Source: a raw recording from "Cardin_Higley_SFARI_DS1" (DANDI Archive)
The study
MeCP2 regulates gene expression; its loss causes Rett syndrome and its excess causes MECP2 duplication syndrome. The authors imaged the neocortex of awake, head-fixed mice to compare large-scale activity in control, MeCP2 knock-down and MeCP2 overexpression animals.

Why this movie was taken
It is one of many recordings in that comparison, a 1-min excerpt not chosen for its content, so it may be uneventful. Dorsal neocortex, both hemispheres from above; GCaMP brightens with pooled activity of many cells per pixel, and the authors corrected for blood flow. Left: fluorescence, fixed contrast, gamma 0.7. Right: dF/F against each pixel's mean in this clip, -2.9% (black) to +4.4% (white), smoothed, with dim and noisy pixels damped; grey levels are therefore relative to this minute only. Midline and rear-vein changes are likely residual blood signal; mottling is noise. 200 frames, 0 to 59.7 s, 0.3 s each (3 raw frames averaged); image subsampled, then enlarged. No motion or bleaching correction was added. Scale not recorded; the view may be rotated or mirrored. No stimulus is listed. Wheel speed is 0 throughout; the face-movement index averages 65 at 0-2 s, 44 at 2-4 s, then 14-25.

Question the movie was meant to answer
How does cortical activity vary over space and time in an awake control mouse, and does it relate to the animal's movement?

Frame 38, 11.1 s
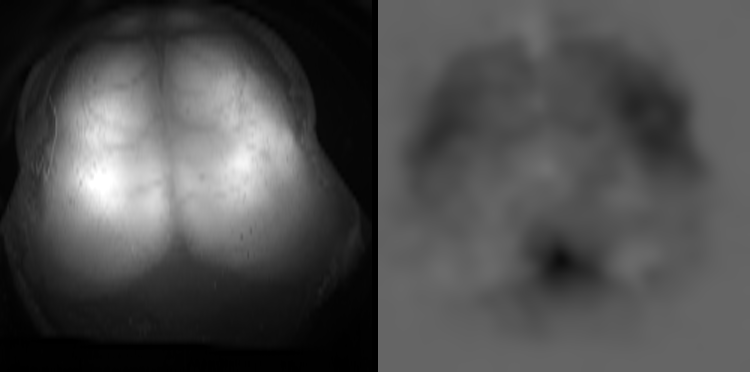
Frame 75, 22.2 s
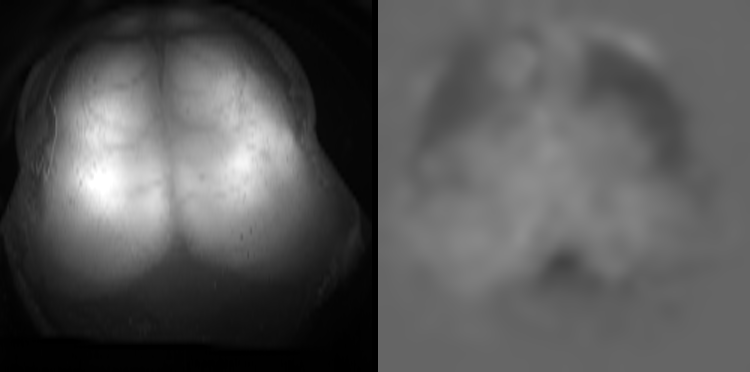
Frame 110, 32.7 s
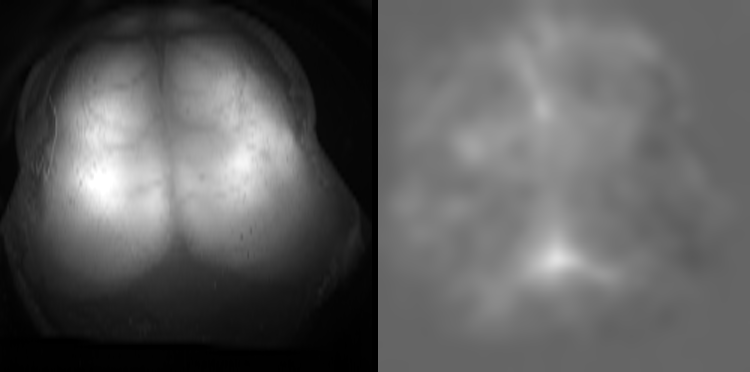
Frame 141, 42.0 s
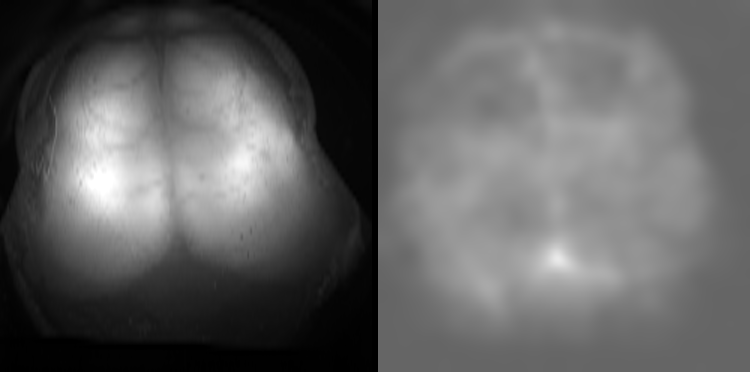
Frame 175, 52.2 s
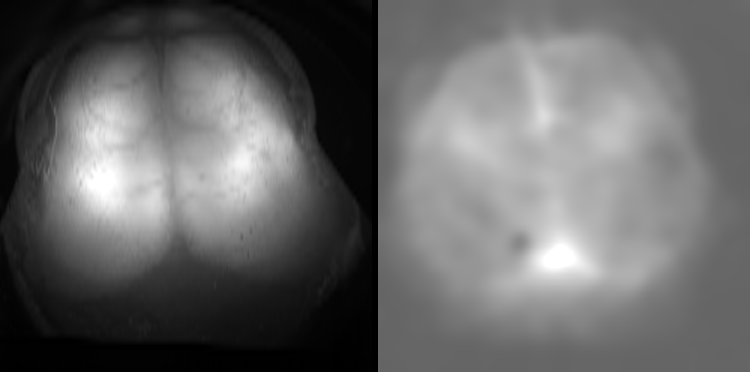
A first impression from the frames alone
A fixed lateral focus fires repeatedly while the rest of cortex is low, and one hemisphere usually dominates. Seen: a small lateral patch returns to the same site at 33.9, 39.0, 47.7 and 49.2 s, when medial cortex and rear veins are at or below average. It is faintly visible at the same site in the lulls at 11.7 and 18.6 s. The same hemisphere is stronger at 39.0, 47.7 and 49.2 s, but its partner is stronger at 51.0 s. Inference: because the veins are low, residual blood signal is a poor explanation, so local calcium activity is likely. Unilateral whisker twitches too brief for the two-second face average, or spontaneous firing in a sensory map with incomplete callosal recruitment, could produce it. The notes discuss these patches mainly as possible precursors of surges; the stable site and side bias are a separate feature.

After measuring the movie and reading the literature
Paired side-of-cortex flashes, brighter on one side
In one minute from one resting mouse, a small spot on the right of the cortex flashed clearly seven times at one fixed place, the mirror spot on the left usually flashed more weakly with it, and six of the seven flashes came about a second after a brain-wide brightening.

Three tests that would settle this could not be run: the calcium-independent channel, an area map, and whisker video at frame rate. Repetition was tested and not found: 0 of 5 other movies show a right-site value above 1%, though the same mouse's other clip reaches 0.97 and resting time there is short.

What is seen is one minute of one mouse. A compact patch on the right flank brightens clearly seven times, always within a few pixels of one place, and a weaker patch appears at almost exactly the mirror position. The left site exceeds its noise in six of the seven events, against one third expected by chance, and the two sites stay correlated at 0.65 after the shared signal is removed. The right patch is larger in 12 of 14 event frames. So the fixed focus and the size bias are there.

Two parts of the first reader's statement do not stand as worded. Whole-cortex signal at the events is no lower than chance, and two of seven events had whole-field signal above zero. And when each side is scaled to its own noise the left has nine events to the right's seven. The bias is one of size, not of how often each side fires. Its cause is open: the right rim as a whole varies more and the left site is dimmer, which points to view or optics, yet the broad signal is not weaker on the left.

Local calcium activity is the likely source, because events last only 0.3-0.6 s and six of seven are positive in raw dF/F; the one at 18.9 s is not. Residual blood signal, small movements of the face, and passive contrast remain possible. Patch and estimated image shift are correlated, but the predicted effect is about 0.04%. Naming the area face or whisker cortex is a guess from position.

One feature was not in the reader's account. Six of seven right events follow a whole-cortex surge by 0.9-1.5 s (p 0.006-0.014 over five peak thresholds), but only six of 18 surges are followed by one, the left side is less consistent, and a surge-triggered average gives p = 0.06. The window was chosen after looking.

The nearest paper opened describes bilateral spontaneous limb and barrel motifs in quiet wakefulness (PMC7026117); others describe bilateral ongoing activity and homotopic barrel maps. This is a further example. Only the post-surge timing might be new, and it rests on seven events.

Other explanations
(1) Brief whisker or face movements, one- or two-sided, driving the patches: about 20%. For: unequal patches at a plausible face site. Against: little; the flat face index (14-25) is a 2 s average and cannot see a twitch. Untested.
(2) Residual blood signal or imperfect correction: about 8%. For: the patch lags the surge by about 1 s, and the veins follow the surges. Against: 0.3-0.6 s duration and compact shape. Low veins alone, the reader's argument, would not exclude a delayed residue.
(3) Independent firing of each side: about 5%. For: 2 frames break a fixed ratio (21.9 and 42.9 s, both left-favouring); 2 of 7 right events have no left event above 2.5 MAD. Against: correlation 0.65-0.80.
(4) Passive contrast when medial cortex dips: about 5%. For: patch and global are negatively related at zero lag (-0.29), and the 18.9 s event is negative in raw dF/F. Against: 6 of 7 are positive in raw dF/F.
(5) Motion: about 2%. For: the right patch correlates with estimated shift (-0.44 in x, 0.33 in y). Against: the predicted effect is about 0.04%.

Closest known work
Nearest: PMC7026117 (Transl Psychiatry 2020; passages opened): spontaneous limb and barrel 'sensory motifs', stated to be bilateral, counted under isoflurane and in quiet wakefulness. Same kind of event. Differs: voltage dye, correlation analysis of one hemisphere, no timing against a surge in the passages read.

PMC6510533 (eLife 2019; passages opened): ongoing calcium and voltage activity is largely bilateral, strongly so in S1, falling with distance from the midline. Differs: no focal lateral events after a surge in the passages read.

PMC5328594 (eLife 2017; passages opened): barrel-neuron spikes map onto barrel and motor cortex and homotopic areas of both hemispheres, awake included; thalamic neurons link to unilateral and bilateral patterns. Differs: spike-triggered; a video legend describes a 2 s depression after the barrel event.

PMC7332290 (eLife 2020; passages opened): facial, whisker and limb movement mapped onto cortex; bears on the movement rival.

PMC10015011 (abstract only): local wave events increase with wakefulness.

What is left as new: only the tendency of the lateral events to follow a whole-cortex surge by about 1 s, 6 of 7 events in one minute of one mouse.

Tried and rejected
Repeated frames: none. Display artefact: not supported, fluorescence panel agrees. Motion: correlated but too small. Preference for low whole-cortex signal: not beyond chance. Fewer events on the left: not so once each side is scaled to its own noise. Direct fronto-lateral to lateral coupling: 0.12. Other movies, with the site allowed to move 15 px: none above 1% on the right.

Raw data handling: averaging three 0.1 s frames, smoothing and enlargement can widen and merge events but would not by themselves make a fixed paired site; they hide sub-0.3 s order between sides. The minute-long baseline affects what counts as 'low', and damping of dim pixels may reduce the left patch. Curvature of the lateral cortex could also alter relative size. The excerpt may simply have caught an active half-minute.

Corrected from my earlier draft: 1.7 is an SD ratio, not a variance ratio; raw positivity holds for 6 of 7 events, not all; the mirror site joins 5-6 of 7 events, not nearly every one.

